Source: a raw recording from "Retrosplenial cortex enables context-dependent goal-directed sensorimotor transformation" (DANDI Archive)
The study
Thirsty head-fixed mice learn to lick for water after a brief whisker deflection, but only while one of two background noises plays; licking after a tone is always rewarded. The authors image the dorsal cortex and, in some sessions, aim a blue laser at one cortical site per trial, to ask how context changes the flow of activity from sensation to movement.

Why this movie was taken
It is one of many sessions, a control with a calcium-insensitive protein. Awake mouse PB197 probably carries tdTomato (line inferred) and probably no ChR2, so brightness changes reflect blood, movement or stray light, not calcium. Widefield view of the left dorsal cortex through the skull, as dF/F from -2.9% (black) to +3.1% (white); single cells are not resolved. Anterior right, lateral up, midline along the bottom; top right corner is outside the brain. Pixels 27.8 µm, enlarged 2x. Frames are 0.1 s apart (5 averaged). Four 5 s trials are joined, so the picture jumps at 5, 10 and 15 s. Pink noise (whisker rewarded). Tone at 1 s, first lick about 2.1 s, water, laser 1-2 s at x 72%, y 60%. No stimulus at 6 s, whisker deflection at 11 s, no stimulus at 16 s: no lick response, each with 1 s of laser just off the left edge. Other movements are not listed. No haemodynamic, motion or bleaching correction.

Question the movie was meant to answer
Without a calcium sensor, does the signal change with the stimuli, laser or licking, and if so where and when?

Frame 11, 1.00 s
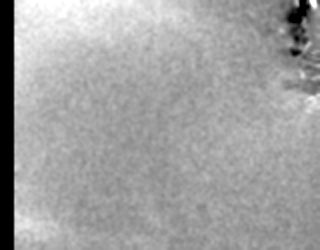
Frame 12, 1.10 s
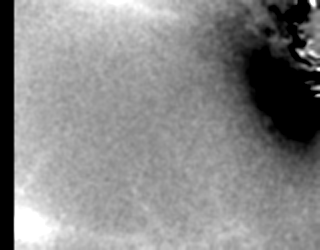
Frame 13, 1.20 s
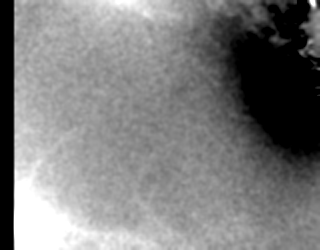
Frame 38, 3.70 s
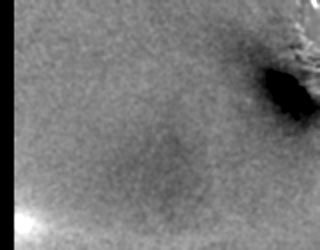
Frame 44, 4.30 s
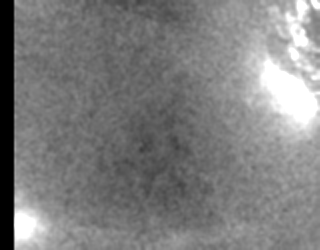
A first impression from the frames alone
Interior patch darkens gradually after licking while the cortical borders recover. Seen: in the tone-reward trial a medial patch darkens relative to barrel cortex from about 2.7 s, reaches about -0.9% by 4.0 s, then spreads into a broad dimming that has mostly lifted by 4.9 s. It is the only clear interior focus in the movie, and it grows while the anterolateral loss is shrinking, so a single shared shift does not explain both. Known: arterioles dilate over about a second and added haemoglobin absorbs light. Inference: blood filling after lick, limb or arousal-related activity. Caution: part of the recovery is a 0.1 s step with vessel outlines, so displacement contributes.

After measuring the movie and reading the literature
Probable limb-area patch dims after mice move
In two mice whose brain fluorescence does not report neural activity, a 2 mm patch of cortex, probably the limb area, dimmed by about half a percent relative to its surroundings one to two seconds after licking in three of four licking trials, possibly because extra blood there absorbs light, although blood was not measured.

The cause is not directly tested here: there is no haemoglobin measurement, limb tracking, raw-frame registration or limb map in the same animal. What is established is a bounded dark patch that follows licking in most, not all, licking trials examined.

In the tone-reward trial of mouse PB197, cortex about 2 mm across, between the whisker sensory, retrosplenial and whisker motor landmarks, becomes darker than its surroundings. Contrast with the surrounding ring falls from -0.05% to about -0.4% at 3.4 s; the other three trials of the clip stay at 0.01 +/- 0.07%. The first reader rightly saw it grow as the border loss shrank. However, clear local onset is 3.1-3.2 s rather than 2.7 s, and the final lifting is mostly field-wide, leaving the patch in place.

Across four tdTomato clips with 16 trials and three mice, the patch appears in 3 of 3 lick trials and 1 of 13 no-lick trials, in two mice. A fourth lick, in a fifth clip, shows no dip, during persistent displacement. The no-lick case follows a border shift, so movement rather than water may be the trigger; unlisted licks remain possible.

Displacement is the chief rival. The patch never appears clearly without a border shift (4 of 5 large-shift trials), deepens partly in steps, and weakens when many movement modes are removed. Yet a border model trained on other trials leaves -0.22 to -0.53% in all four patch trials and only -0.06 to +0.07% in the other twelve; removing the four leading fast modes leaves -0.20 to -0.54%. A slow out-of-plane shift would escape these tests.

In a calcium mouse (PB187), the main tone-lick focus lies within the patch. Dark maps project negatively on it, -0.52 to -0.87 against -0.27 to +0.34 in trials without a patch. Calcium rises at the tone, when the laser also starts; in tdTomato mice the patch trails first lick by 1.1-2.2 s. That order suits a blood response to local activity, but the comparison crosses animals and rests on one trial; a second lick trial matches less well.

A vascular response confined to limb cortex during locomotion is already known (PMC7556878), and delayed negative tdTomato signals occur in visual cortex (PMC8285666). The source paper concentrates on the first 120 ms and, in what I read, describes no such late control signal. What remains is a modest caution for late, uncorrected signals near limb cortex. Green reflectance with limb tracking and registration would decide.

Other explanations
1. Pure tissue or focus displacement, about 20% as main cause. For: no clear patch without a border shift; stepwise deepening; vessel outlines; 6-8 modes from the other trials absorb most of it (-0.16, -0.08); removing six fast modes lowers it to -0.29, -0.28, -0.18, -0.44. Against: border-matched frames lack it (main -0.59 versus -0.02; rec_16214284 -0.46 versus -0.06), the held-out border model separates all 16 trials, and main trial 2 has a comparable shift without a patch, though shorter (11 versus 27 frames). A slow out-of-plane shift would escape these tests.
2. Licking or water as specific trigger, about 10% (may coexist with a blood signal). Against: the no-lick patch, 1 of 13. Licks outside the response window are unlisted, so it is not excluded.
3. Global arousal-related blood change alone, about 5%: explains the later broad dimming, not a bounded patch.
4. Laser heating or bleaching, about 3%. Against: laser close by at x 61%, y 60% without licking, no patch (0 of 1); patches with three other laser positions including off the brain. All lick trials in the laser movies had the laser on the brain, so reward without laser is untested apart from rec_16214319.
5. Neuronal fluorescence such as flavoprotein or a mislabelled indicator, about 2%: wrong sign and excitation colour.

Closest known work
PMC7556878 (opened, passages), nearest: arteries inside the fore/hindlimb area of somatosensory cortex dilate much more during locomotion than those just outside (it cites Gao 2015). Same: movement-linked vascular response limited to limb cortex. Differs: treadmill running and direct vessel imaging; left as new is a dip after licking trials in uncorrected tdTomato widefield, in two mice.
PMC8285666 (opened, passages): widefield tdTomato controls in a whisker-licking task; negative intrinsic signals in visual cortex about 1 s after a visual stimulus, positive ones in midline and frontal regions. Same: delayed negative tdTomato signal. Differs: visual cortex; no limb patch after licking in the passages read, supplementary figures not seen.
PMC12119086 (opened): region- and behaviour-dependent GFP signals attributed to haemodynamic occlusion; chewing and licking named as strong sources of brain motion. Differs: V1 and ACC, running and gratings.
PMC9010417, PMC11931294: abstract openings only; locomotion and haemodynamics in awake mouse sensory cortex.

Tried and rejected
Modes learned from the other trials: residual contrast at 3.5-3.9 s is -0.37 (1-2 modes), -0.29 (4), -0.16 (6), -0.08 (8); inconclusive, since high modes may fit the patch. Correlation with the calcium map alone is not specific: no-lick rec_16214284 trials 3 and 4 reach -0.35, trial 3 -0.49 in another window, and movement frames -0.24 to -0.31; slope separates better. Border matching was poor for rec_16214346 trial 4 (distance 1.04). In rec_16214319 dips of about -0.4 at 13.8 s do not have the patch's shape (map r -0.56 with the main patch); r is +0.42 at 2.6-4.1 s and +0.60 at 24-25 s, but vessel outlines dominate the latter, so that movie neither supports nor refutes. Processing: subtracting a fixed percentile per pixel cannot create a time-varying patch, and comparison is within trial, so joins every 5 s cannot either. Averaging 5 frames and smoothing 0.8 px are far below its duration and size. Missing motion correction could contribute. Trials end at 5 s, so its full decay is not seen. My earlier count of 11 other no-lick trials was wrong; it is 12.

